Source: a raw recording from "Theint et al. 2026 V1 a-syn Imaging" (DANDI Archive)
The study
The authors inject primary visual cortex (V1) of Thy1-jRGECO1a mice with alpha-synuclein pre-formed fibrils, which seed aggregates, or a control solution, and image neurons in awake mice through a cranial window over the following months.

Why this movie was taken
It is one of many recordings of spontaneous activity or responses to drifting gratings, made to compare activity between treatments and over time. Here the awake, head-fixed mouse faces a black screen 2 months after injection; the file does not say which injection it received. Two-photon imaging, upper layers of V1. Left: jRGECO1a fluorescence, a red calcium indicator that brightens when neurons and their processes fire; aggregates are not reported. Right: same field, dF/F above each pixel's 30th percentile in this clip, black 0% to white +106%; faint flickering grain is photon noise. Pixels 1.1 µm. The 59.6 s clip (150 frames, 0.4 s apart, each averaging 4 raw frames at 10 Hz) is part of a 3000-frame recording. Frames were rigidly aligned and smoothed; motion in depth remains. Orientation may be rotated or mirrored.

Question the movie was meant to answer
How active are V1 neurons without visual stimulation, and does alpha-synuclein pathology affect this activity?

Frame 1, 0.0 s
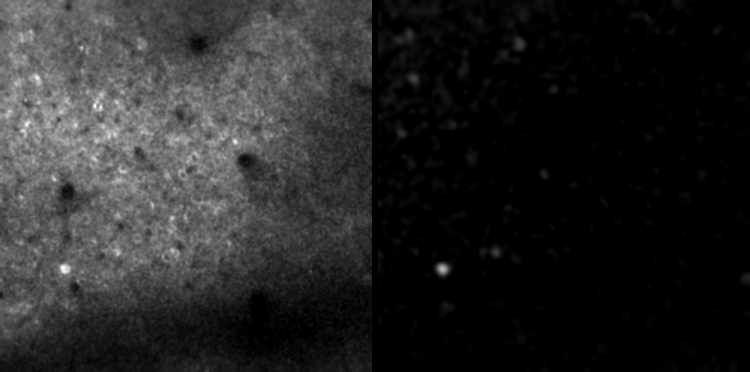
These are layer 2/3 neurons, probably, in the visual cortex of an awake mouse. The Thy1 promoter drives jRGECO1a mainly in excitatory pyramidal cells, seen here as small rings because the indicator is largely kept out of the nucleus. Between them lies neuropil, a haze of dendrites and axons too fine to resolve. Blood vessels carry no indicator, so the round dark gaps are probably vessels dipping through the plane, and the broad dark band is probably the shadow of a larger surface vessel.

When a neuron spikes, voltage-gated channels admit calcium, which the indicator reports within a fraction of a second and which then decays more slowly than the spikes. With only a black screen, firing should be driven mostly by recurrent cortical input, thalamic input and arousal. Alpha-synuclein normally sits at presynaptic terminals, where seeded aggregation could disturb transmission; the experiment asks whether spontaneous firing changes. One clip of unknown treatment cannot answer that.

At this moment the network is mostly quiet. One soma-sized spot is strongly raised above its baseline, probably a neuron during or just after a burst, and a few others are faintly raised. Most cells that look bright in raw fluorescence are near baseline, so their brightness reflects indicator level rather than current firing.

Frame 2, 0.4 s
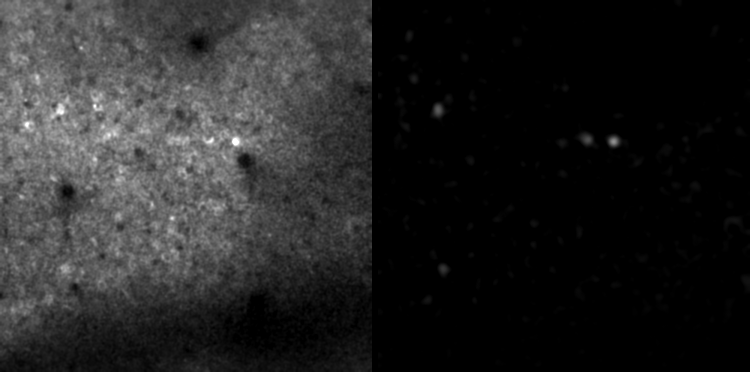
Activity has passed from one neuron to a few others, so firing here is sparse and brief rather than sustained. The cell that dominated before has lost most of its jRGECO1a signal within 0.4 s. It has probably stopped or slowed its firing, and calcium is being pumped and buffered away; the drop fits this indicator's decay, known from other work to take a few tenths of a second.

Meanwhile three separate spots rise from near baseline: one beside a vessel, a nearby cell with a crescent of bright cytoplasm, and a third far across the field. Each probably fired one or more spikes since the last frame. The near pair may share input, but a single coincidence cannot show that they are connected, and 0.4 s averaging hides who fired first. Tissue moving in depth is a less likely cause, because scattered cells change in opposite directions while most of their neighbours stay near baseline.

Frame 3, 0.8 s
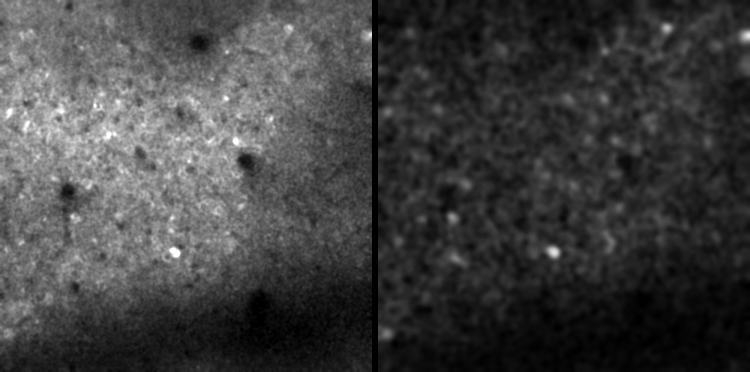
The cortical network has switched from a few isolated cells to a shared rise in activity: within 0.4 s, jRGECO1a signal lifts by about a quarter across nearly all the neuropil. Because neuropil pools calcium from countless dendrites and axons, and is known to be highly coherent over hundreds of micrometres in V1 (PMC5519560), many inputs probably became active together, as happens in spontaneous cortical events or shifts in arousal seen in other work; without pupil or running data, the trigger is a guess.

Only a few cell bodies rise far above this background, most strongly one that was near baseline a moment ago and another at the field's edge. Widespread input therefore probably brings only a minority to strong firing. A thin, bent, faintly raised structure may be a dendrite. The earlier neighbouring pair has decayed almost into the haze.

Vessel interiors, which hold no indicator, also brighten in rough proportion, as expected if their faint light is blurred in from the surrounding tissue; they therefore cannot separate neural activity from a change in overall brightness. The rise is uneven, from about 15% to just over 30% across the field, and individual cells change independently, which favours neural activity.

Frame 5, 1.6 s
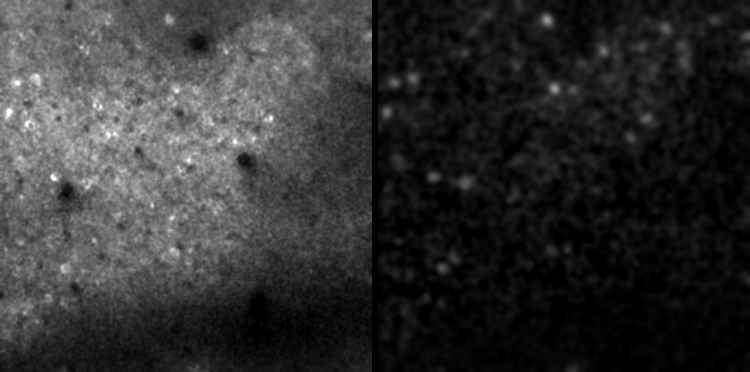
The shared rise is ending, and firing has returned to scattered cells. The neuropil's jRGECO1a signal falls through 1.2 s and has lost most of its rise by 1.6 s, so the broad input was probably a brief burst that stopped, leaving calcium to be cleared over a few tenths of a second.

Individual neurons follow their own timing. The cell that led at 0.8 s stays high at 1.2 s while the neuropil around it fades, then drops to a faint ring. It probably kept spiking beyond the shared event, as did a cell in the upper field that is strongest at 1.2 s. A cell near the upper vessel rises by 1.2 s and remains raised. At the field's side, one of two neighbours is up by 1.2 s and the other only at 1.6 s, when another cell farther in also peaks. Roughly a dozen cells are now modestly active against quieter neuropil. The late cells may be responding to recurrent input from the burst, or firing independently.

Some dark gaps and rings also change shape, so slight movement in depth may contribute to a few of these apparent rises. The possible dendrite has faded and remains unconfirmed.

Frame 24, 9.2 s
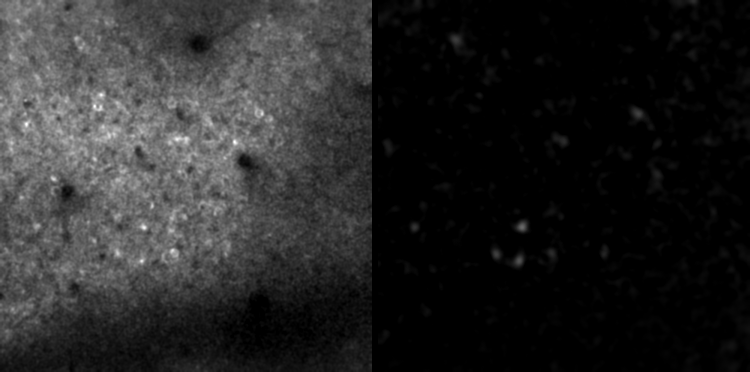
The network moves through changing small groups of firing neurons, separated by near silence, and one broad event interrupts it late. At 4.0 s a few well-separated cells are strongly raised, and by 4.8 s almost all are at baseline. The neuropil lifts faintly at 5.6 s on the side toward the vessel shadow, where one soma builds up to become very bright by 6.8 s, so it was probably bursting on local input, while a different set of cells is active elsewhere.

Some neurons return: a cell beside a vessel is active at 1.6 s and again at 6.8 and 8.4 s, and one at the upper field edge at 4.0 and 6.8 s but not 5.6 s. This recurrence suggests that some cells are more excitable or share recurring input.

At 8.0 s almost no soma stands out, yet by 8.8 s the neuropil has risen broadly, more than at any time since 0.8 s, and about five cells are strongly active, including one in the row between the vessels. This shared input is brief: by 9.2 s the neuropil is back below baseline, with only a loose cluster still weakly raised. Several bright rings also disappear as others emerge, so movement in depth may account for some weak signals.

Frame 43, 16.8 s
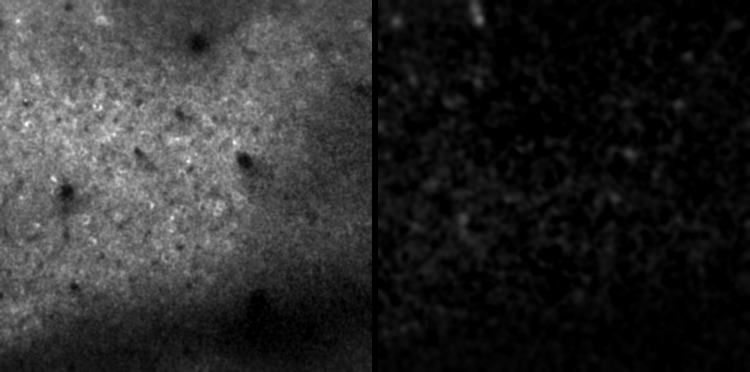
The network alternates between weak shared activity and near silence, with several of the same neurons firing again when it is active. Neuropil jRGECO1a lifts slightly by 10.4 s, when a central cell is about to flare (10.8 s), and again by 12.8 s. It falls to its lowest by 14.4 s, when almost no soma is raised, then jumps back broadly within 0.4 s at 15.2 s, led by one strongly active cell between the vessels. Synaptic drive probably waxes and wanes across the local circuit, perhaps with arousal.

One neuron in the row of bright cells between the vessels is raised at 10.4, 12.8 (strongest) and 15.6 s, but not at 14.4 s, when that row is still in focus, so this pause is probably real. A cell beside a vessel also rises at 10.8, 11.6 and 15.2-15.6 s. Such repeats suggest higher excitability or shared input.

By 16.8 s activity is weak again, except for an elongated signal at the upper edge, probably one or two neurons. At 11.6 and 16.8 s, however, the row fades and other rings appear, so depth motion, not silence, may explain its absence there.

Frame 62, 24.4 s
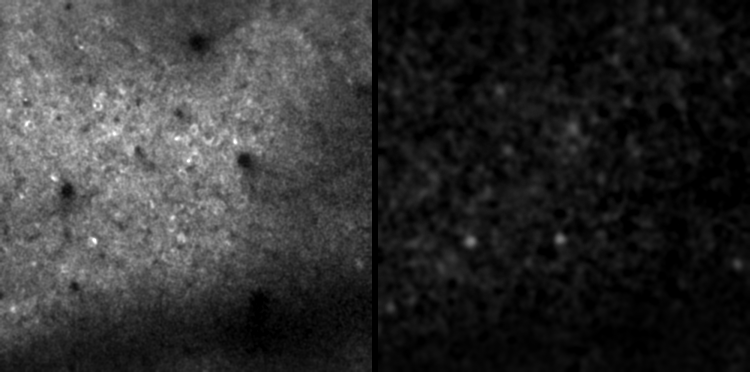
The network keeps alternating between near silence and weak shared activity, with a few neurons joining each upswing. Neuropil jRGECO1a is below baseline at 18.0 s, lifts briefly at 18.4 s and broadly by 22.0 s, drops almost everywhere by 23.2 s and rises again by 24.4 s, so synaptic input probably comes and goes within a second or two.

One neuron is raised at 20.8, 22.0 and 24.4 s but not at 23.2 s. It probably shares some of the network's input without simply following it, since at 20.8 s it is active while the neuropil is still near baseline. A close neighbour is raised beside it only at 22.0 s, so even adjacent cells do not always fire together.

A cell beside a vessel does the opposite: it stands out clearly at 17.6 and 21.2 s and faintly at 18.0 and 23.2 s, all while the neuropil is quiet, and at 19.2 s alongside a brighter neighbour. It may fire independently, but the rings in focus at 18.0 and 23.2 s look alike and differ from those at 24.4 s, so depth motion could contribute to both patterns.

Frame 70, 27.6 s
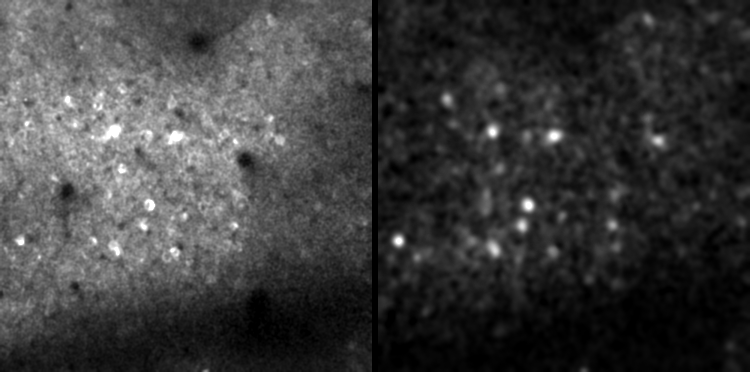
The network falls nearly silent and then produces its strongest joint firing so far. Neuropil jRGECO1a drops by 24.8 s and is very low at 26.4 s, when only one cell beside a vessel stands out clearly. By 27.2 s the neuropil has lifted broadly, so many inputs probably became active together, perhaps with a shift in arousal.

Neurons join at different times. A few somata are already bright at 27.2 s. By 27.6 s two cells in the row between the vessels have risen sharply, and several others, including a close pair farther in, have joined. One early cell has already faded, while another stays high. Recurrent excitation may recruit the later cells, though they could simply respond more slowly to shared input.

The cell beside the other vessel is again raised during quiet (24.8 and 25.6 s) and not during the burst. The tissue shifts in depth exactly as the burst begins at 27.2 s, perhaps because the animal moved, as axial shifts of several micrometres can accompany behaviour in awake mice (PMC7318612); some cells bright at 27.2 s may thus have come into focus. The focus is steady from 27.2 to 27.6 s, so the later increases are probably real firing.

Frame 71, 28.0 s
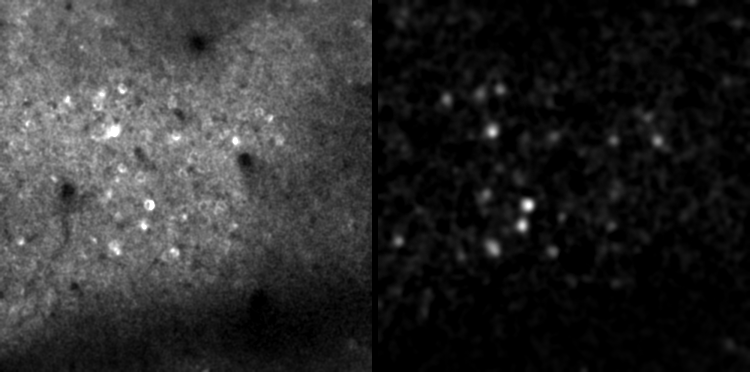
The joint burst is ending, but its neurons are not switching off together. The neuropil's jRGECO1a signal falls to near baseline within 0.4 s, so the shared input has probably stopped, while the close pair stays almost as bright as before. These two cells are probably still spiking or have just stopped. Somata may also clear calcium more slowly than thin dendrites and axons, which have more membrane per volume.

The two cells in the row between the vessels now diverge: one remains strongly raised, while the other drops to a faint signal. Similar clearance alone would not readily explain this, so the second probably stopped firing sooner. Several weak somata emerge, including one beside a vessel and two above the row, perhaps recruited late.

Some rings and a thin dark vessel-like line also become clearer, so a slight depth shift may contribute to these weak rises and to the row cell's drop.

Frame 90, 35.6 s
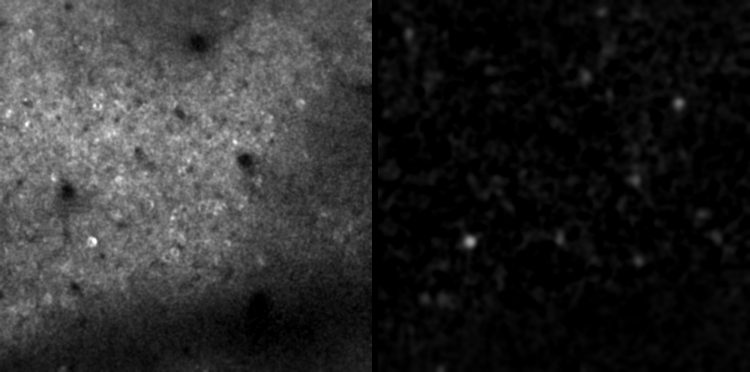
The network does not rebuild its full burst, but weak shared rises keep returning between spells of scattered firing. At 29.2 s the neuropil's jRGECO1a signal lifts again with no soma responding strongly; by 29.6 s it is higher and three well-separated cells have joined. It is back near baseline by 30.4 s, then jumps within 0.4 s at 31.2 s, again with only a few strong cells. The input therefore still recruits a minority; inhibition or spike adaptation after the burst may limit the rest, or the input may be weaker. Of the close pair, one cell is still faintly raised at 29.2 s while the other has faded, so their activity also ends at different times.

From 32.0 s other neurons fire with little shared input. One beside a vessel is raised at 29.2-29.6, 32.0 and, most strongly, 34.0 s, when a cell about 70 µm away is equally bright; it probably fires repeatedly. Another, below that vessel, appears at 34.4 s, fades, and is stronger at 35.6 s, suggesting separate bouts.

The row's bright rings are no longer distinct and other rings are visible, so depth motion probably hides some burst cells; their silence is unproven.

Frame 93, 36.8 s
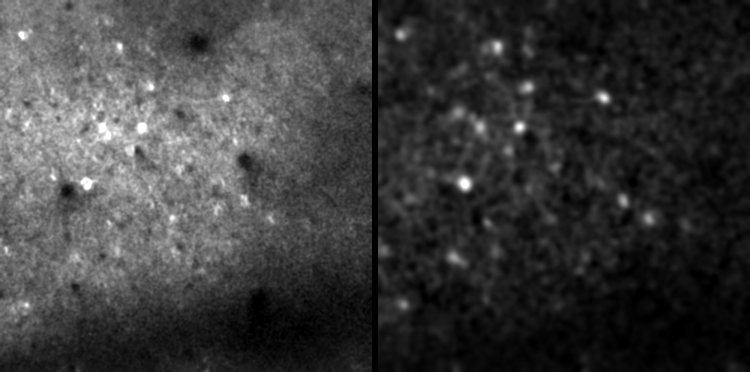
The network leaves its quiet stretch and enters another joint event. Through 36.4 s only isolated cells are active, though the neuropil has begun to creep up: the cell below the vessel fades within 0.4 s, and one beside that vessel is modestly raised at 36.0 and 36.4 s. By 36.8 s the neuropil's jRGECO1a signal lifts broadly and about a dozen somata are raised, so many inputs probably became active together, perhaps through recurrent excitation or arousal. No spread across the tissue is visible; any order among the cells is hidden within 0.4 s.

The strongest cell lies on the vessel's other side, while the one active before the event no longer stands out, as in the earlier burst. A faint thin line leads from another bright soma, probably a dendrite filling with calcium as the cell fires.

However, the tissue jumps in depth in this same 0.4 s, the largest such shift so far: many rings vanish and others come into focus. In awake mice such shifts accompany movement (PMC7318612), so the mouse may have moved as activity rose. Which cells joined is therefore uncertain, since some are probably bright because they have just entered the plane. The broad neuropil increase is the better evidence for a real event.

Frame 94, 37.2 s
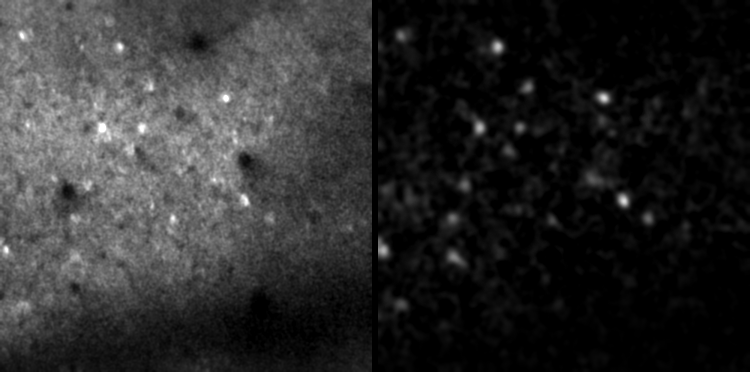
The joint event is already ending, as quickly as the earlier bursts did, and its neurons again separate. The neuropil's jRGECO1a signal falls to near baseline within 0.4 s, so the shared input was probably brief. The strongest cell, beside a vessel, drops to a faint signal and one row cell dims by more than half, whereas another row cell, one near the upper edge and the soma with the possible dendrite stay raised. These probably kept spiking or had fired more recently, although some may look bright only because they now lie in the plane.

The possible dendrite is no longer visible although its soma stays bright, which fits faster clearance from a thin process, but could also mean it left the plane. A few cells rise against the falling background, notably one beside the far vessel and one at the field's side, perhaps recruited late through recurrent excitation.

The tissue stays at its new depth through this frame. The neuropil's fall therefore cannot be a return to the old plane, which makes the preceding rise more likely to have been neural, and the strongest cell's drop is probably a real end to its firing. The mixture of falling, persisting and rising cells supports this.

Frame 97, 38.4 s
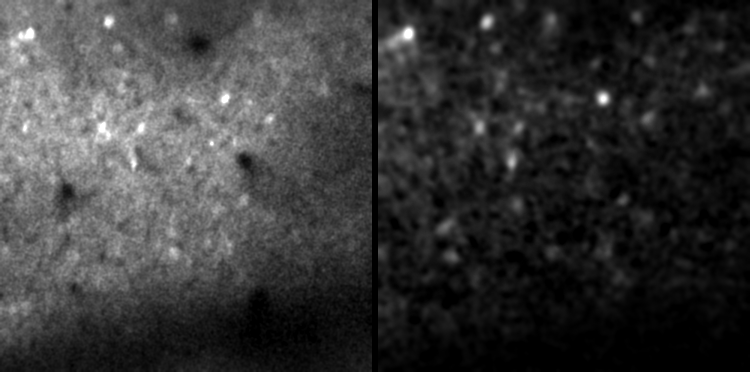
The network goes quiet and then begins to re-engage, this time over at least 0.8 s rather than in one step. The neuropil's jRGECO1a signal is near baseline at 37.6 s, lifts slightly at 38.0 s and further at 38.4 s, most clearly on the side away from the far vessel, so synaptic input is probably building again.

The membership of the active group changes. The cell beside the far vessel stays raised at 37.6 s, then fades as the neuropil rises, while one of two neighbours near the upper edge becomes steadily brighter and another upper-edge soma joins by 38.4 s. One neuron farther in has looked raised ever since the depth shift at 36.8 s, so part of its signal may come from having entered the plane; its further rise to 38.4 s more likely reflects spiking. Of two central cells, one fades and returns while its partner stays modestly raised, suggesting renewed spiking in the first.

The new focal plane is largely held over these frames, so most of this turnover is probably neural, although a few raw rings still blur or emerge.

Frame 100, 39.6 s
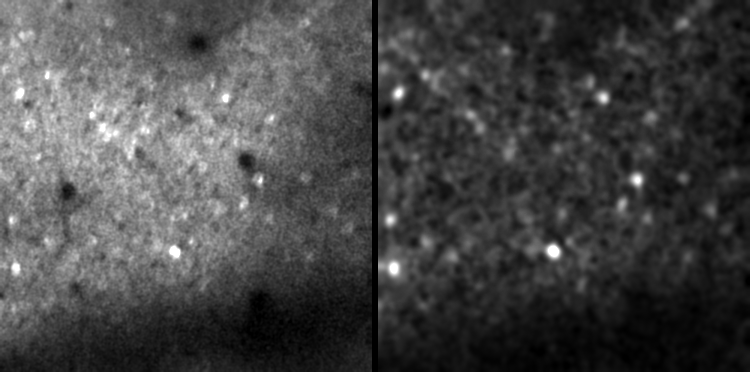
The network's slow build-up continues into another shared event, the strongest neuropil rise so far. The neuropil's jRGECO1a signal stays raised at 38.8 and 39.2 s and reaches more than 20% above its quiet level by 39.6 s, so synaptic input probably accumulates over more than a second, unlike the abrupt earlier events.

The group of bright neurons also changes almost completely. The upper-edge cells fade. A central cell and one beside a vessel peak at 39.2 s, then dim as that vessel's other neighbour and several distant somata brighten at 39.6 s. The neuron farther in remains raised, dipping and recovering. The shared input may recruit different cells in turn, because thresholds differ or inhibition ends each response.

That reading is insecure, however, because the tissue jumps to yet another depth between 39.2 and 39.6 s, as abruptly as at 36.8 s and again while activity rises, perhaps because the mouse moved. The vessel's other neighbour and the side cells were not visible before the jump, so they may simply have come into view already active. The strongest new soma was already faintly visible at 38.4 s, so its brightening is more likely to include real spiking.

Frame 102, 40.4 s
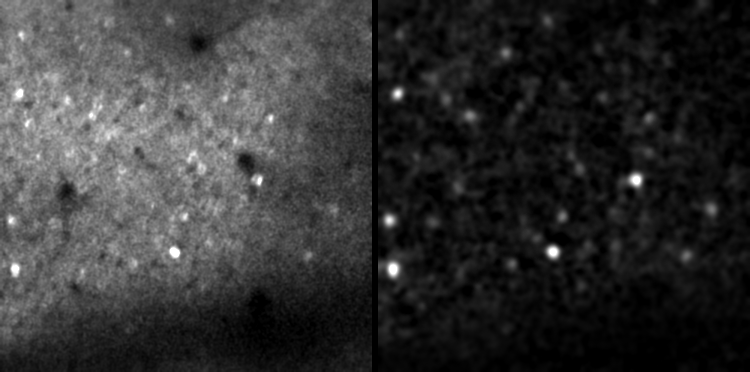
The shared event ends over about 0.8 s, but five neurons keep a strong calcium signal after the surrounding network has quietened. The neuropil's jRGECO1a signal falls partway at 40.0 s and most of the way to baseline by 40.4 s, so the common synaptic input has probably stopped. Three cells at the field's side, one beside a vessel and the strongest soma stay bright throughout.

Such persistence would outlast the indicator's usual decay, known to halve within 0.2 s in these mice (PMC6181368), and so could mean continued spiking from cell-specific input or higher excitability. But all five became bright together when the tissue shifted depth at 39.6 s, and the plane has stayed there since. Part of their signal may come from sitting better in focus than during most of the clip, and saturation of the display hides any decline. Continued firing is therefore possible rather than shown.

Other neurons respond more briefly within this steady plane, which makes their changes more secure: the neuron farther in, raised since 36.8 s, fades by 40.4 s, and several weaker somata, including a pair between the vessels, brighten at 40.0 s and dim by 40.4 s. They may be recruited late, as in earlier events.

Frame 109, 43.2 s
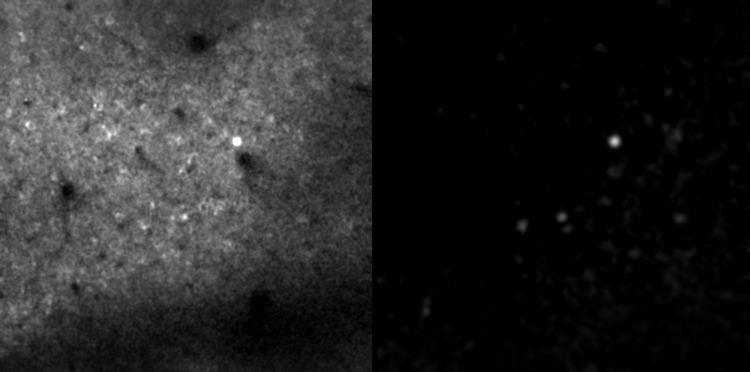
The network's quiet at 40.4 s was only a pause: the neuropil's jRGECO1a signal rises broadly again at 40.8 s, eases at 41.2 s and drops below baseline by 41.6 s. Shared synaptic input probably returned briefly and then stopped.

The five persistent neurons do not end together. Two side cells dim as the neuropil rises, while the third fades by 41.2 s as its immediate neighbour brightens. The strongest soma holds through 40.8 s, then drops, as another cell below a vessel fires. Because the tissue keeps nearly the same depth until 41.2 s, this turnover probably reflects firing that really ends at different times, through different thresholds or inhibition. By 42.0 s the tissue has drifted back toward, but not exactly to, its earlier plane.

During a weaker recovery one central cell and another in the upper field jump to strong signals at 42.0 s, and a second central cell joins at 42.4 s. Both central cells stay high at 42.8 s, even as the neuropil falls, so they probably keep spiking without much shared drive. By 43.2 s both are faint and the network is nearly silent, except for one cell beside a vessel that has abruptly brightened, probably firing independently.

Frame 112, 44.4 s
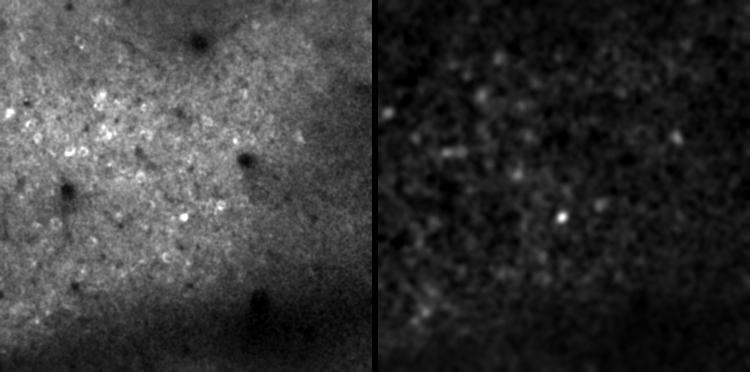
The network completes its collapse and then re-engages abruptly. The cell beside the vessel falls from strong to barely raised jRGECO1a signal by 43.6 s, when neuropil and almost all somata are near their lowest. It is still visible in raw fluorescence, so its burst was probably brief and has ended.

At 44.0 s a few weak somata rise at the field's side, and the neuropil lifts slightly toward the vessel shadow. The broad increase appears only by 44.4 s, so shared input probably arrived within the last 0.4 s. One central cell, active at 42.4 s and since faint, jumps to the strongest signal, whereas its earlier partner does not stand out. Its rapid return suggests that it readily fires on shared input. A side cell precedes the broad rise, and a neighbouring pair joins with it.

Many raw rings change by 44.4 s, so depth motion may inflate the weaker rises, but the central cell was already in focus, making its firing more secure.

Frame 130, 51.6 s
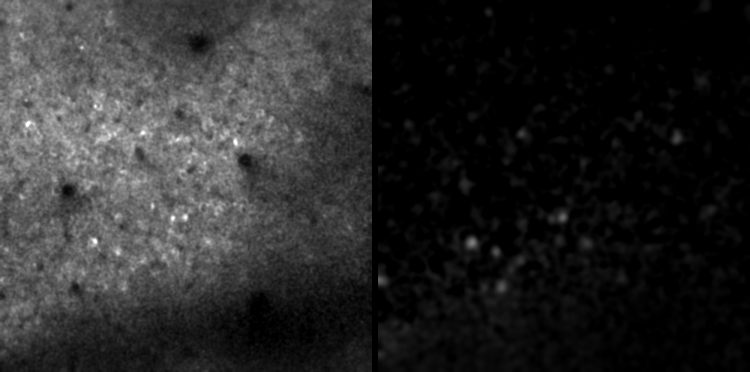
One central neuron stays active through several swings of the network, which then reaches a strong joint event and falls quiet. That cell, which led at 44.4 s, has raised jRGECO1a signal continuously until about 51.2 s, dipping at 46.8-47.2 s. This far outlasts the indicator's decay, so it probably fires repeatedly, as does a weaker cell beyond the nearby vessel.

By 49.2 s about ten somata are bright, including two near the central cell, a pair between the vessels and one toward the upper edge. The neuropil is only modestly raised, so recurrent excitation may drive these cells. Some are returning members: one of the two near the central cell and one of the pair were also strongly raised in the 27.6 s burst and at 8.8 s. A subset of neurons therefore probably shares input or connections and fires together repeatedly, although these moments may also share a similar focus.

By 50.4 s most have returned to near baseline; only the central cell and a close neighbour stay clearly raised, probably still spiking. At 51.6 s neuropil is near baseline, with a few weak cells elsewhere. The central cell remains visible in raw fluorescence, so its decline is probably real, though changing rings elsewhere suggest that depth motion exaggerates some turnover.

